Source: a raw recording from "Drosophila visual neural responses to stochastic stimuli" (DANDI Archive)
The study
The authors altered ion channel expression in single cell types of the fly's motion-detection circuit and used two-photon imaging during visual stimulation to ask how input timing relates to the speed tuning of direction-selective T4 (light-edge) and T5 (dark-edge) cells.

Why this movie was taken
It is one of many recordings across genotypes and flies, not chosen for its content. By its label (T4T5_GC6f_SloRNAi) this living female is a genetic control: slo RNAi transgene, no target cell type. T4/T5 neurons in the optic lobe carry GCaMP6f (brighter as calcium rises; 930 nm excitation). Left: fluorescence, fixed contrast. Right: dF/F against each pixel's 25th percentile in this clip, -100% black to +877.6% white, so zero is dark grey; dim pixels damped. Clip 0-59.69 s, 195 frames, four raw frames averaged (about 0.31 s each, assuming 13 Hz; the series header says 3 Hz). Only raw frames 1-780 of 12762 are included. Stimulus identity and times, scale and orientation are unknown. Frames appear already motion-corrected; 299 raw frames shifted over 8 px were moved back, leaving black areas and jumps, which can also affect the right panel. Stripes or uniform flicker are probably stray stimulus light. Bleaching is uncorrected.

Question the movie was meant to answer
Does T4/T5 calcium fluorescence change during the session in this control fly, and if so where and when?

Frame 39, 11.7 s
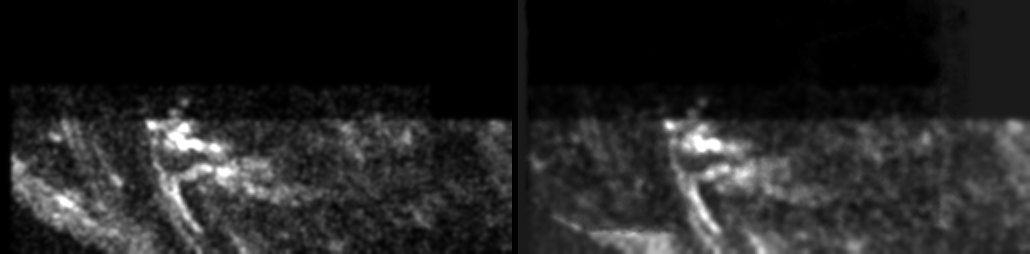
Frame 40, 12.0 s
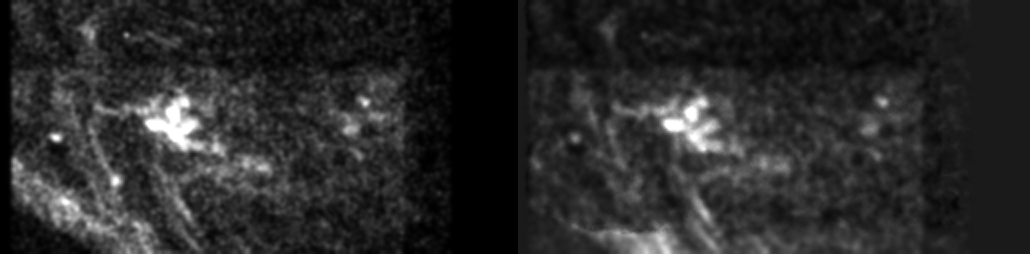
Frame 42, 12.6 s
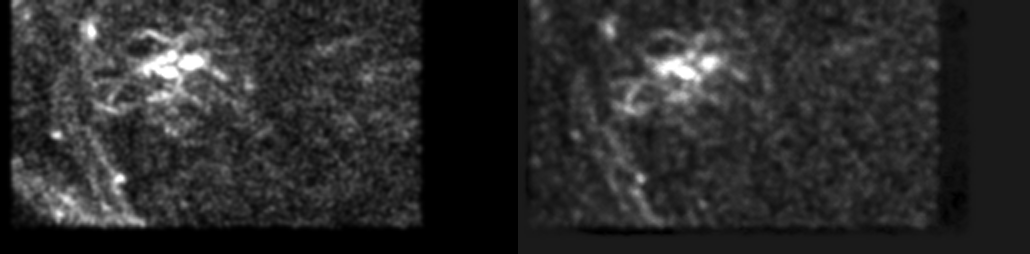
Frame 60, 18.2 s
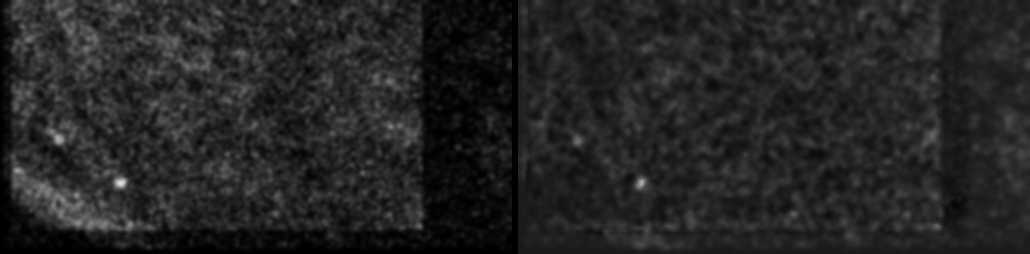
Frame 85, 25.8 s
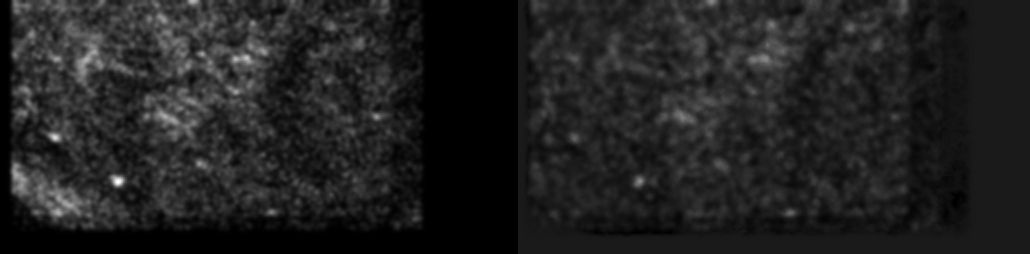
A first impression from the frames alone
Opposite-direction sweeps appear to run along laterally offset terminal tracks, possibly two oppositely tuned lobula plate layers. Frames: at matched depth along the sweep axis, the first-sweep swellings (12.0, 12.6 s) lie in the part of the close-up nearer the oblique band. The reversed sweeps (33.8, 34.5 and 45.8 s) lie clearly farther from the band. The original lower punctum is in nearly the same place at 12.0, 12.6, 33.8 and 34.5 s, so sideways misalignment is a poor explanation. The weak patch nearest the band at 25.5 s, in a same-direction sweep, falls on the first track, although another 25.5 s patch lies on the reversed track. The tracks seem to overlap near the edge beyond the lower punctum. Established: T4/T5 subtypes preferring opposite directions end in different lobula plate layers. Inference: the clip may separate two layers, which the notes said could not be resolved.

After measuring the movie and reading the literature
Opposite activity sweeps follow separate strips
In two of five usable recordings of control flies, waves of activity running one way light up one strip of nerve endings and waves running the other way light up a neighbouring strip, which fits the known layering of direction-sensing cells and is not a new discovery.

What could not be tested comes first. The clip has no stimulus log, layer marker or scale, so neither direction tuning nor lobula plate layers are shown here; only 780 of 12762 raw frames were available. What can be seen is where activity runs.

T4 and T5 terminals are known to be sorted by preferred direction into four lobula plate layers (PMC5582866). In the main movie, five waves cross the field, three up and two down. Four of five lie on two separate strips: the first two upward waves nearer the oblique band, both downward waves farther from it. Row-matched offsets between directions are 30-71 px, against 12-17 px within a direction. Small blocks classed by the first wave of each direction kept that preference in the second: 88% of 66 against 24% of 55. The landmark moved 8 px or less, in the opposite direction.

Several measurements go against a clean story. The last upward wave, cut off by the clip end, lies between the strips. Blocks preferring the first upward wave do not prefer the third (35%). The two downward maps resemble each other only weakly. The visible puncta change from about frame 121, so focus probably shifted.

A second fly of the same label answers the drift question. In 15982825, five of five waves fall on two strips, about 75 px apart in single frames, two landmarks stay within 2 px, and the fifth wave returns to the first strip. Projection, averaging and excerpting are therefore poor explanations for the offset: it appears in single frames of both movies and without any displaced frames in 15982825. Four-frame averaging cannot create it; the excerpt does limit the number of waves to five and truncates the last.

It is not general in this sample. With the main movie, two of five scorable movies show the full pattern. Tm3 is mixed, CT1 and 15983056 do not separate, and Mi1 could not be scored. Different imaging planes might explain this, but that is untested.

The best explanation is two neighbouring, oppositely tuned lobula plate layers (about 0.8 for these two movies). Two neuropils remain the main rival, since nothing labels either. Nothing here is new: direction-specific layers of T4/T5 terminals are published (PMC5582866; PMC5047565; PMC8769539). The source paper could not be opened, and its record does not mention this.

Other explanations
1. Sideways drift or misregistration. For: in the main movie complete up-sweeps are early and down-sweeps later; U3 is intermediate. Against: landmark moves 8 px or less, the wrong way; in 15982825 landmarks stay within 2 px while the front moves about 75 px and returns. 0.02 as the whole cause; it may shift U3.
2. Focus change. For: puncta swap after about frame 121, before D2 and U3. Against: D1 already lies on the far strip with the original puncta in view; 15982825 returns to its first strip. 0.04.
3. ON/OFF polarity (T4 versus T5) separates the strips. For: polarity unknown. Against: T4 and T5 of one preference share a layer, and strips go with direction in both flies. 0.04.
4. Two neuropils (lobula plate and lobula or medulla dendrites) rather than two layers. For: no marker; a separate right-hand patch also responds. In 15982825 that patch prefers the up epochs (95th percentile 127 and 116 in e1, e5 against 38 and 45 in e3, e4), in the main movie it does not (71, 41, 41, 74 in e1-e4); my earlier statement that it responds to both directions was too broad. Against: the two central strips are parallel neighbours. 0.10.

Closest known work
Nearest: PMC5582866 (Haag et al. 2017; passages opened). It states that T4/T5 project to four lobula plate layers by preferred direction (1 front-to-back, 2 back-to-front, 3 up, 4 down) and describes a pixel-wise preferred-direction image (its Figure 4a, not seen), homogeneous within each layer. Same: direction-dependent strips from T4/T5 calcium. Differs: known stimuli and identified layers there; here the sweep is followed without a log. Left as new: nothing biological, only that raw clips of this dataset show it in 2 of 5 scorable movies.
PMC5047565 (2016; passages opened): four cardinal directions activate specific sublayers of T4/T5 terminals; GCaMP5, gratings.
PMC8769539 (2022; passages opened): ON and OFF edges, GCaMP6f in T4/T5 terminals, tuning by layer.
Maisak et al. 2013 is cited through PMC5582866 and was not opened.

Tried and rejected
Rigid shift as the cause (needs 68-88 px, landmarks 8 px or less). Projection artefact: single-frame fronts and mean projections, not only maxima, give the same offset in the main movie and 15982825. Drift only: rejected by 15982825. Tm3 as a clean repeat: rejected by a check. CT1 and 15983056 as repeats: rejected. Right-hand patch as evidence against two neuropils: withdrawn. Mi1 not scored. Source paper could not be opened.

